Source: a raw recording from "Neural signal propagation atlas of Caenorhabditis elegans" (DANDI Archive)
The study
The authors activate single head neurons one at a time with a cell-sized two-photon spot, usually about every 30 s, while imaging calcium across the head, to measure how activity propagates between neurons and compare this with the anatomical wiring.

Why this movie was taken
It is one of many such recordings, not chosen for what it shows. Worm 49 is an immobilized, awake L4 larva, wild-type background (AML462), with nuclear GCaMP6s (brighter = more calcium) and the light-activated actuator GUR-3/PRDX-2 throughout its neurons. Left: fluorescence; small spots are neuronal nuclei, much larger blobs probably not neurons. Right: dF/F against the first 7 s, orange up, blue down, saturating at +/-100%, each frame averaged with the one before; movement gives paired orange and blue edges. Pulses: OLQVR, 7.4 to 7.9 s; an unidentified neuron, 38.2 to 38.7 s. A ring marks the aim from 3 s before, red during the pulse; a flash only then may be laser artefact. Maximum projections of about 25 planes, 2 volumes/s, 0 to 58.99 s; no motion or bleaching correction. Scale not recorded; the view may be rotated or mirrored.

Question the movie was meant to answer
Does calcium change in the targeted neuron or in others after each pulse, and if so where, when and in which direction?

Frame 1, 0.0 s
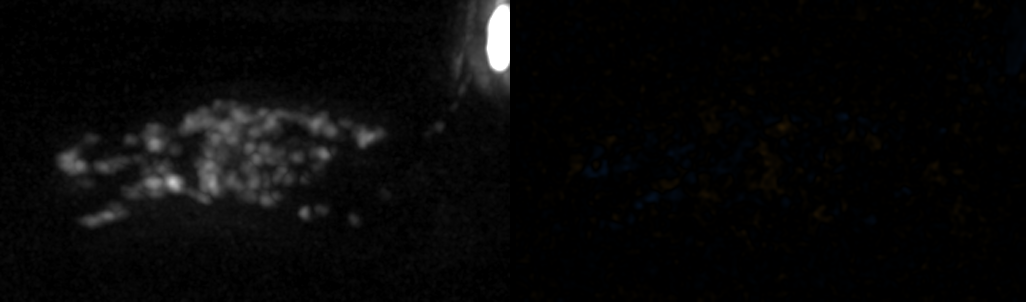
The system is the brain of a living *C. elegans* larva: fewer than 200 head neurons, packed in ganglia around the nerve ring, a neuropil where their processes meet. Looser groups of nuclei lie at one end, separated by a dim gap from a dense cluster. The looser groups are probably the anterior ganglion on the nose side, the gap the nerve ring, and the dense cluster the ganglia behind it.

Many of these neurons signal with graded voltage changes. Depolarization opens calcium channels, and calcium drives transmitter and neuropeptide release, while gap junctions pass current directly. Nuclear GCaMP6s reports that calcium with some lag and a slow decay. Light acting through GUR-3/PRDX-2 should depolarize one chosen cell, first OLQVR, a ciliated mechanosensory neuron of the nose that is known to be glutamatergic. The test is whether its calcium rises, and whether partners are then excited, inhibited or unaffected.

No pulse has been given yet. Nuclei differ in brightness, which may reflect resting calcium but also expression level and overlap in the projection. Changes from baseline are faint, scattered and of both signs, so no neuron stands out as strongly active. The very bright body far from the ganglia is probably not a neuron.

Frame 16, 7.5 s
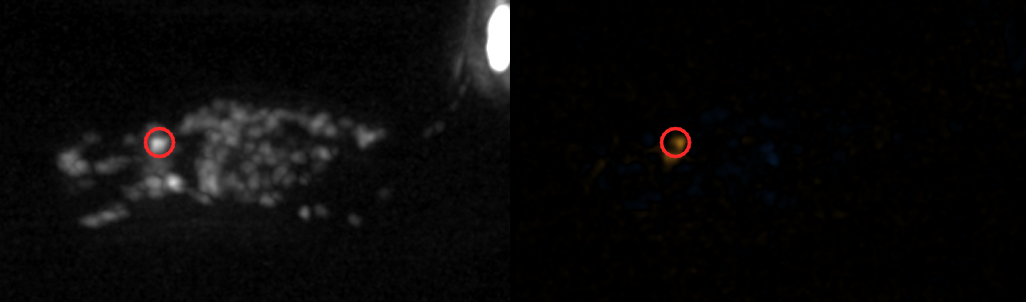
OLQVR is now under the laser, and the signal at its nucleus has risen clearly above the scattered flicker of the previous seven seconds. If this is calcium, light has acted through GUR-3 and PRDX-2, probably by way of hydrogen peroxide, to depolarize the cell and open its voltage-gated calcium channels. Such a rapid rise during the pulse could also be laser-excited fluorescence, so only brightness that outlasts the light will show that OLQVR responded.

A second patch brightens just outside the aimed spot, perhaps an overlapping neighbour or light spreading beyond the target; it is too early to call it transmission. Elsewhere the neurons show only faint changes of both signs, much like those before the pulse, so no distant partner has clearly responded. The target lies among the looser nuclei beside the gap, and OLQ cell bodies are known to sit in the anterior ganglion, which supports the orientation proposed earlier.

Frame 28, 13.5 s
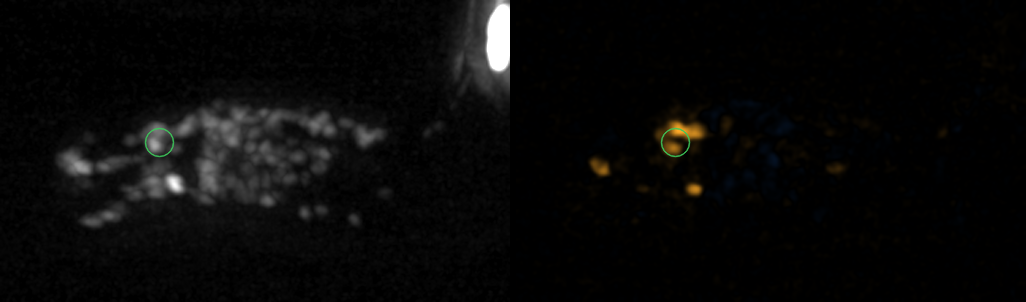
Calcium is now climbing in a small group of head neurons, seconds after the light ended. The flash at OLQVR and its outside patch had almost gone by 8.5 s, so both were probably mostly laser artefact. A separate rise then begins inside the aimed spot by about 10 s and grows, a delay of 2 to 2.5 s from the pulse's start that would fit slow GUR-3 signalling and nuclear GCaMP6s lag.

Cells bordering the spot follow from about 10.5 to 11 s and soon change proportionally more than the target. A nucleus nearer the nose brightens from about 11.5 s. Across the anterior ganglion, the far flank of an already bright nucleus brightens clearly by 12.5 s; it may be that cell or an overlapping neighbour. A cell far back in the dense cluster rises only weakly, by about a third, but as early as the bordering cells. These separate patches lack paired dimming, so movement alone is unlikely.

This order suggests excitation spreading from OLQVR, perhaps through gap junctions or glutamate. Scattered light acting on neighbours, or spontaneous shared activity, remains possible. Faint decreases in the dense ganglia predate the pulse, so they are poor evidence of inhibition.

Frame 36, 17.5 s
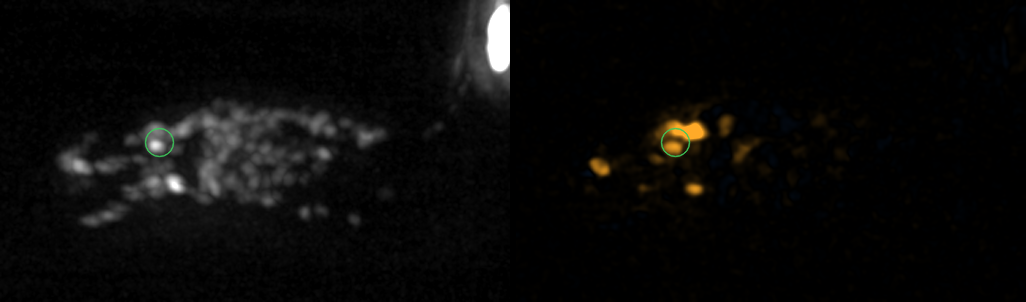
The excitation is now being held and is extending modestly into the ganglia behind the nerve ring. OLQVR's calcium remains raised almost 10 s after its pulse, at nearly twice its starting level and far too long for laser artefact. Its frame-to-frame fluctuation is shared with nuclei far behind the ring, so it is mostly small movement in depth on top of a steady rise. Lasting GUR-3 signalling, graded depolarization and slow nuclear calcium clearance could all contribute. Its posterior neighbour climbs to saturation by about 15 s, while the nose-side nucleus and the cell across the anterior ganglion stay active.

At the front of the dense cluster, a patch that was faint at 13.5 s strengthens, and a broader one just behind it emerges from about 15 s. A nucleus much farther back also begins a slow climb from about 15 s, still faint. These later rises fit recruitment through synapses or gap junctions. Other work places OLQ neurons in an electrically coupled nose-touch circuit through RIH, whose own touch responses could last up to 25 s (PMC3145979), but these cells are unidentified, and spontaneous activity could also explain them.

The early weak rise far back has faded, so it was not sustained recruitment. The faint decreases also largely disappear, further weakening the case for inhibition.

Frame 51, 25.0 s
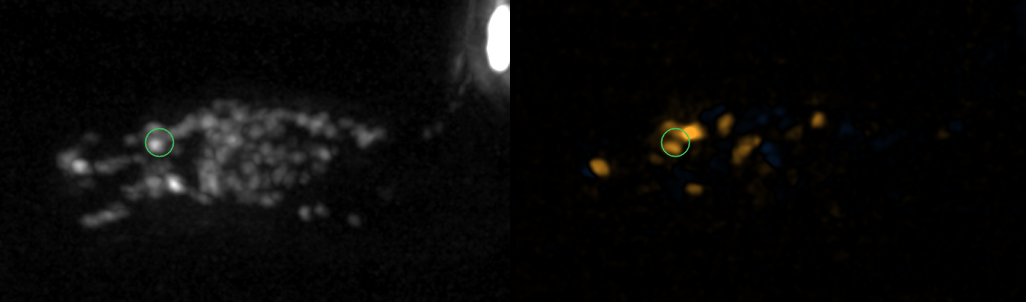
The response is now shifting from some of the first-recruited cells toward the ganglia behind the nerve ring. OLQVR's calcium stays clearly raised 17 s after its pulse, close to its plateau, while the cells bordering it and the cell across the anterior ganglion decline gradually. Their depolarizing drive is probably weakening, with calcium pumps and slow GCaMP6s release setting the pace. The posterior neighbour is still the strongest, and the nose-side nucleus keeps most of its rise.

The broad patch at the front of the dense cluster keeps strengthening, while the patch ahead of it peaks near 20 s and then holds. The nucleus much farther back, faint at 17.5 s, climbs steadily to about twice its starting brightness. That ramp started some 7 to 8 s after the pulse and lasts about 10 s, slow for a direct fast synapse; it fits slow, multi-step or peptide signalling, but also spontaneous activity.

Faint decreases grow beside the broad front patch from about 22.5 s. They could be inhibition, but adjoining a rise, they may only be slight movement in depth, since the head hardly shifts sideways.

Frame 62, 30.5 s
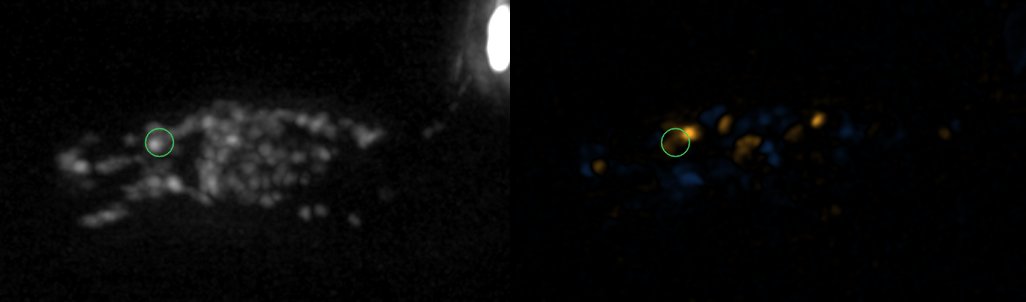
The anterior ganglion's response is now splitting: several recruited cells decay, one falls below where it started, and OLQVR itself stays active. The cells bordering OLQVR fade, and even the posterior neighbour, though still strong, has shrunk from its peak. The nose-side nucleus drops most between 27 and 28 s. OLQVR remains about 50% above its starting level on average; its dip at 30.5 s and rebound at 28.5 s are the shared flicker of movement in depth. Where the rises fade, depolarization has probably weakened, leaving pumps to clear the calcium.

Both front patches of the dense cluster and the nucleus farther back hold their rise. Persistent synaptic or peptide drive could sustain them, as could spontaneous activity.

The bright nucleus across the ganglion does not stop at baseline: it dims steeply from about 25 s and by 28 to 31 s is about a quarter below its pre-pulse brightness. This is the decrease seen there, with weaker ones in its neighbours, and one isolated nucleus behind the ring falls by about a third. Several nearby nuclei stay constant and most of the head loses only a few percent, so bleaching or sideways drift alone cannot explain it. A fall in tonic activity, perhaps through inhibition, is plausible; a local shift in depth is not excluded.

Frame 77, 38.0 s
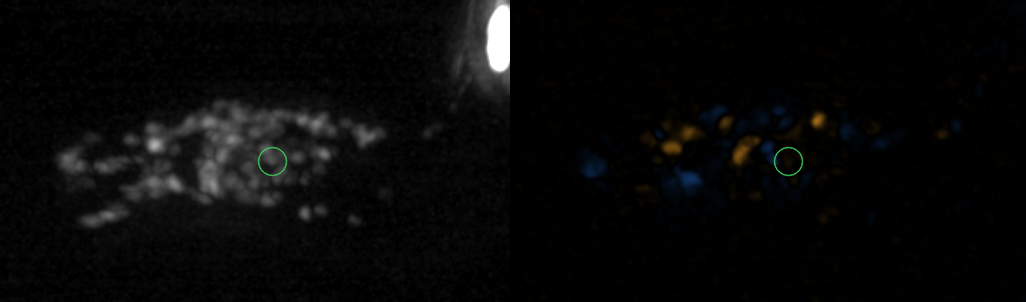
Activity from the first response persists in parts of the brain and has fallen below its start in others, so the second pulse will reach a brain that has not returned to baseline. The posterior neighbour of OLQVR loses its near-saturated calcium signal over these 7.5 s, as expected if its depolarization has ended and pumps are clearing calcium. OLQVR itself is still raised by about half; it flickers in step with the broad front patch and with nuclei far behind the ring, which suggests shared movement in depth rather than repeated firing.

The nose-side nucleus loses its rise by 32 s and continues to about a quarter below its pre-pulse brightness. The bright nucleus across the ganglion keeps dimming, to little more than half of its own. Other anterior nuclei hold steady over the same time, so uniform bleaching does not account for these losses. Reduced activity is the more likely reading, although a local shift in depth remains possible, and nothing here shows which cell, if any, caused it.

The rises behind the nerve ring largely persist, with no pulse sustaining them. The next target, an unidentified neuron in the dense cluster, shows little change. Its pulse has not begun.

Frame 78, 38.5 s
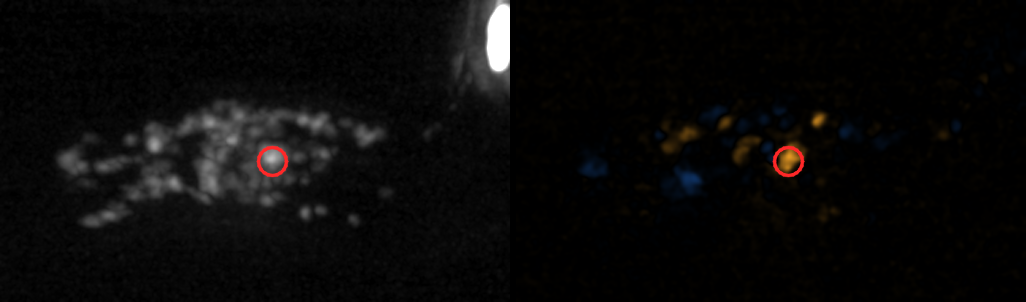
The second targeted neuron, in the dense ganglia behind the nerve ring, is now under the laser. Its signal jumps from almost no change to a strong rise within a single volume, and the nucleus also brightens in the raw fluorescence. GUR-3 may already be depolarizing this cell, but after the first pulse a similar flash had almost gone by 8.5 s, and OLQVR's separate rise began only 2 to 2.5 s after that pulse started. Most of this jump is therefore probably laser artefact. The fainter brightening just outside the spot could be spilled light or an overlapping neighbour, so it does not yet show transmission.

No other neuron has clearly responded. The nucleus farther back keeps its earlier rise, and the decreases in the anterior ganglion stay much as they were. OLQVR and the broad front patch weaken together, as they had strengthened together, which again favours shared movement. A real response by the target must outlast the light.

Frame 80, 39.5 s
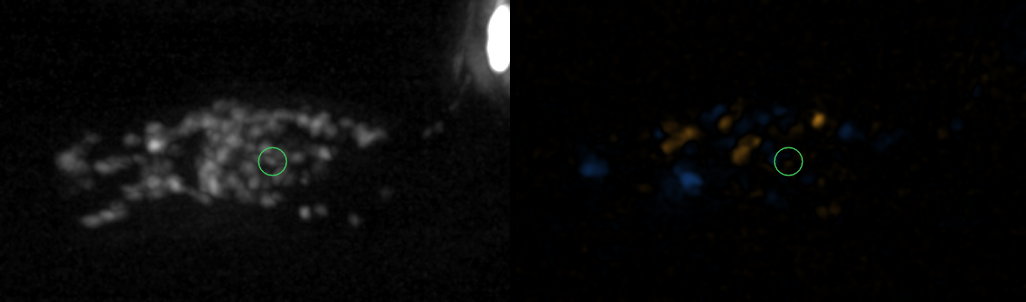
The second target shows no lasting calcium rise so far, about 1 s after its pulse. The nucleus is back to its usual raw brightness by 39.0 s; its dF/F stays high then only because that frame is averaged with the pulse frame, and by 39.5 s almost nothing remains. Nuclear GCaMP6s releases calcium too slowly for such a drop, so the flash was essentially all laser artefact. The brightening just outside the spot vanishes with it, so that was probably spilled light rather than a recruited neighbour.

The target may still respond. OLQVR's own rise began 2 to 2.5 s after its pulse started, and GUR-3 signalling is probably slow here too.

No other neuron has clearly joined or fallen silent. The farther-back nucleus and the anterior decreases persist, and the broad front patch and the signal around OLQVR recover slightly together, within their earlier shared flicker, so this is poor evidence of transmission.

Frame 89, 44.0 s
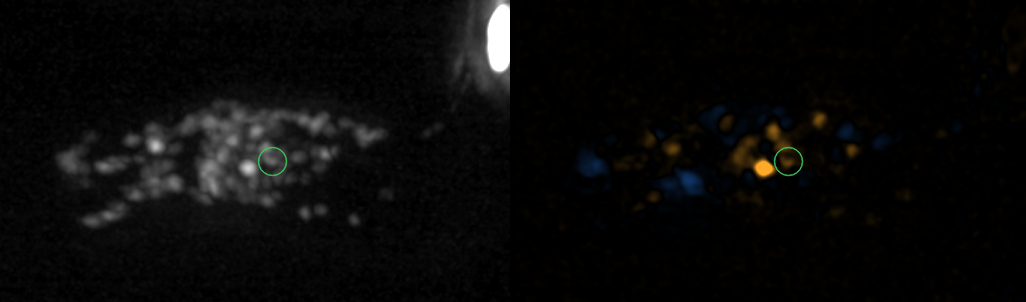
A strong calcium response is now rising behind the nerve ring, but mainly in a neuron beside the second target. This neighbour, just on the nose side of the spot, begins to brighten faintly by about 40.5 s, climbs steeply from 42 s and is saturated by 43 s. Its nucleus also brightens to about four times its starting level in raw fluorescence long after the light ended, so this is neither laser artefact nor an edge created by movement.

The target shows only a modest rise, clear from about 42.5 s, roughly 4 s after its pulse started. A second nearby nucleus joins from about 41.5 s, a smaller one farther back from 42 s, and a cell lying between the second nucleus and the target begins a slower climb at 42.5 s.

The neighbour leads the target by about 2 s, so simple relay from the target is not established. A strong synapse or gap junction could amplify a weak depolarization, but stray light acting on the neighbour's own GUR-3, or spontaneous activity, could also explain it. The neighbour's delay of about 2 s, unlike the target's, resembles OLQVR's after the first pulse.

OLQVR only flickers, and the anterior decreases hardly change, giving no clear evidence of new inhibition. The nucleus much farther back begins to lose the rise it has kept since the first pulse.

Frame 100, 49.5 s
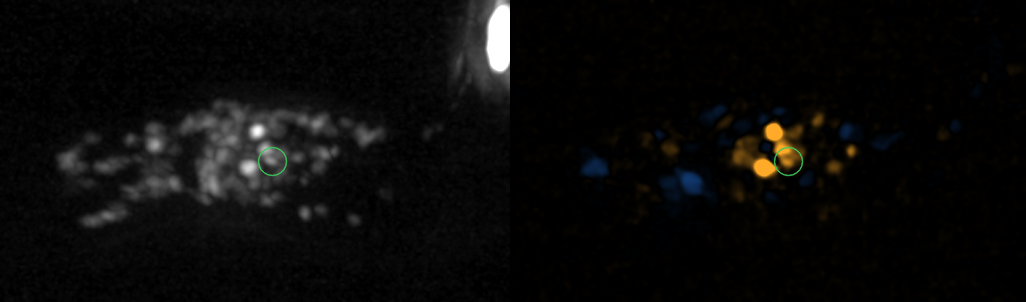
The excitation behind the nerve ring is now a sustained response shared by a small group of neurons around the second target. The nose-side neighbour stays saturated 11 s after the pulse. The second nearby nucleus climbs from moderate to saturated within about 1 s, by 45 s, then keeps brightening in raw fluorescence. The cell between it and the target, which began to rise at 42.5 s, climbs steadily and is near saturation by 47 s. The target's own rise strengthens to about twice its starting brightness; a brief dip near 48.5 s coincides with one at OLQVR and is probably movement in depth.

The target has therefore probably responded, although a cell at another depth could overlap it in this projection. Staggered starts fit recruitment through synapses, gap junctions or peptides, with sustained depolarization keeping calcium high. The second nucleus lies well outside the spot, making direct stimulation less likely there, but spontaneous shared activity remains possible. A further nucleus behind the target starts to rise by about 48 s.

The anterior ganglion does not join: its decreases hardly change, so the excitation stays local and new inhibition is not evident. The nucleus much farther back keeps fading as this group rises.

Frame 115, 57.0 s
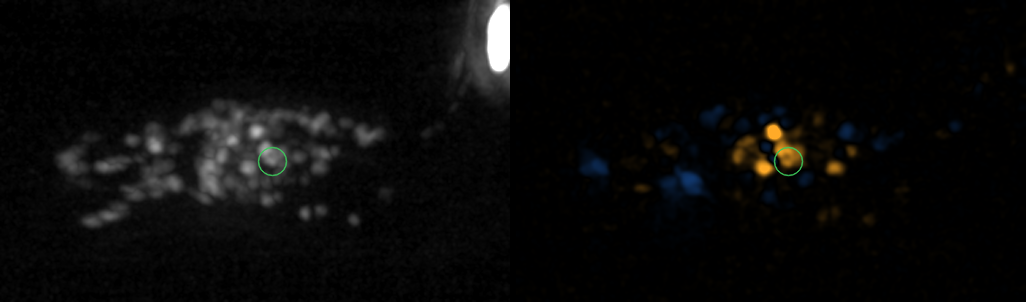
The excitation around the second target is now waning, each cell at its own pace. The nose-side neighbour, first to respond, declines most: its nucleus dims to about 60% of its peak raw fluorescence, and its saturated core shrinks without disappearing. The second nearby nucleus remains saturated in dF/F but has also dimmed, and the cell between it and the target eases. Weakening depolarization, with pumps clearing calcium and GCaMP6s releasing it slowly, would explain this gradual decay.

The target brightens at 50.5 to 52 s, then settles at roughly twice its pre-pulse brightness, still present 18 s after its pulse. The signal around OLQVR and the broad front patch flicker up at that same moment, so the peak may be partly movement.

One nucleus farther behind the target strengthens until about 52 to 53 s, to nearly three times its starting level, and largely holds. It is the cell that rose weakly and briefly soon after OLQVR's pulse, so it may receive input from several sources, by multi-step or peptide routes, or be spontaneously active. The nucleus much farther back that had stayed raised since the first pulse has instead lost most of that rise. Anterior decreases hardly change, so inhibition by this pulse remains unsupported.

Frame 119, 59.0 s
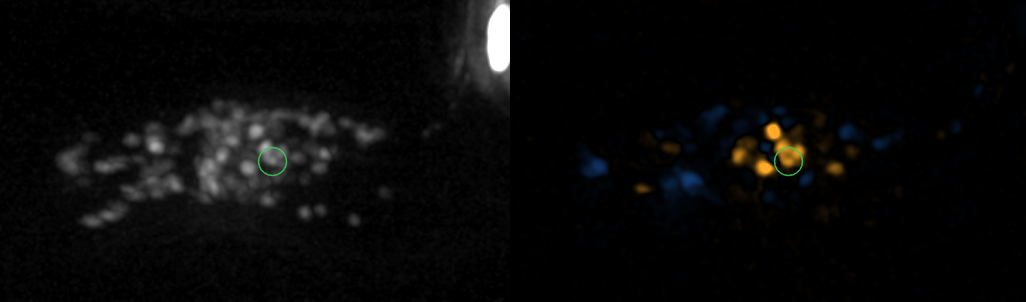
The neurons around the second target stay excited to the end of the recording, more than 20 s after the pulse, with little change over these 2 s. The nose-side neighbour and the second nearby nucleus remain near saturation, and the target stays at about twice its starting brightness. This probably reflects lingering depolarization plus slow calcium clearance and GCaMP6s release. The raised signal at and beside the target now separates into several lobes, one of which is still strengthening, so it probably combines closely packed or overlapping nuclei, and the target's own share is uncertain. The nucleus farther behind it eases slightly.

Both pulses were thus followed by calcium rises in or at the target and in neighbours that changed proportionally more. OLQVR rose 2 to 2.5 s after its pulse began; after the second, a neighbour rose at about 2 s and the target only at about 4 s. The first group lay mainly in the anterior ganglion and the second behind the nerve ring. Single trials cannot separate transmission from stray light or spontaneous activity. The anterior decreases, present before the second pulse, persist almost unchanged, so inhibition by that pulse is not shown.

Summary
Head neurons in *C. elegans* signal through graded voltage changes, synapses, gap junctions and peptides. Nuclear GCaMP6s reports the resulting calcium with a lag. Before 7 s, the neurons showed only faint changes of both signs. OLQVR's flash at 7.5 s was probably mostly laser artefact. A separate rise began there by about 10 s, followed by bordering cells from 10.5 to 11 s, a nose-side nucleus and a cell across the anterior ganglion. Patches behind the nerve ring strengthened from about 13 to 25 s, and a nucleus farther back climbed slowly from about 15 s. Between 25 and 38 s the bordering cells decayed and OLQVR fell only to about 50% above its start, while a bright nucleus across the ganglion and others near the nose dropped below baseline. After the second pulse, the target's flash vanished by 39.5 s. A neighbour then rose from about 40.5 s and saturated by 43 s; a second nucleus rose from about 41.5 s, and the target and a cell beside it from 42.5 s. This group waned slowly but stayed raised at 59 s, while the nucleus farther back lost most of its earlier rise.

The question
The movie answers this partly. Calcium rose at both targets and in other neurons, and the rises long outlasted the laser. OLQVR rose 2 to 2.5 s after its pulse began; after the second pulse a neighbour rose at about 2 s and the target at about 4 s. Frames from 10 to 17.5 s show the OLQVR-associated rises, mainly in the anterior ganglion; frames from 40.5 to 49.5 s show those behind the nerve ring, still present at 59 s. Overlapping nuclei leave the second target's own share uncertain. Calcium also fell: the bright nucleus across the anterior ganglion rose after the first pulse, then by 38 s had dropped to little more than half its starting brightness. Most other nuclei kept theirs, so bleaching alone does not explain it. The fall began some 17 s after the first pulse and preceded the second, so inhibition by either target is not established. One trial per target cannot separate transmission from stray light or spontaneous activity.

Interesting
1. The bright nucleus across the anterior ganglion brightened with the first response, then fell steadily to little more than half its starting level by 38 s; the nose-side nucleus fell by about a quarter. This could be a post-excitation undershoot or loss of tonic activity. Confidence is moderate: uniform bleaching and sideways drift are unlikely, but a local depth shift is not excluded, an overlapping cell may carry the rise, and individual nuclei also dim in other recordings of this dataset. Tracked nuclei with a calcium-insensitive red reference and no-pulse controls would test it.

2. The second target's nose-side neighbour rose about 2 s earlier and more strongly than the target. It could amplify a weak input, or its own GUR-3 could have caught stray light. The order is clear, the cause is not. Identify it, aim beside it, and repeat in *unc-13*, *unc-31* and innexin mutants.

3. A nucleus far behind the nerve ring ramped up over about 10 s and kept its height to about 42 s, while the cells bordering OLQVR decayed and OLQVR itself lost part of its rise. This suggests persistent peptide or recurrent drive, though lasting OLQVR activity could also feed it. Confidence is low: one trial cannot exclude spontaneous activity. Repeated pulses and *unc-31* mutants would help.

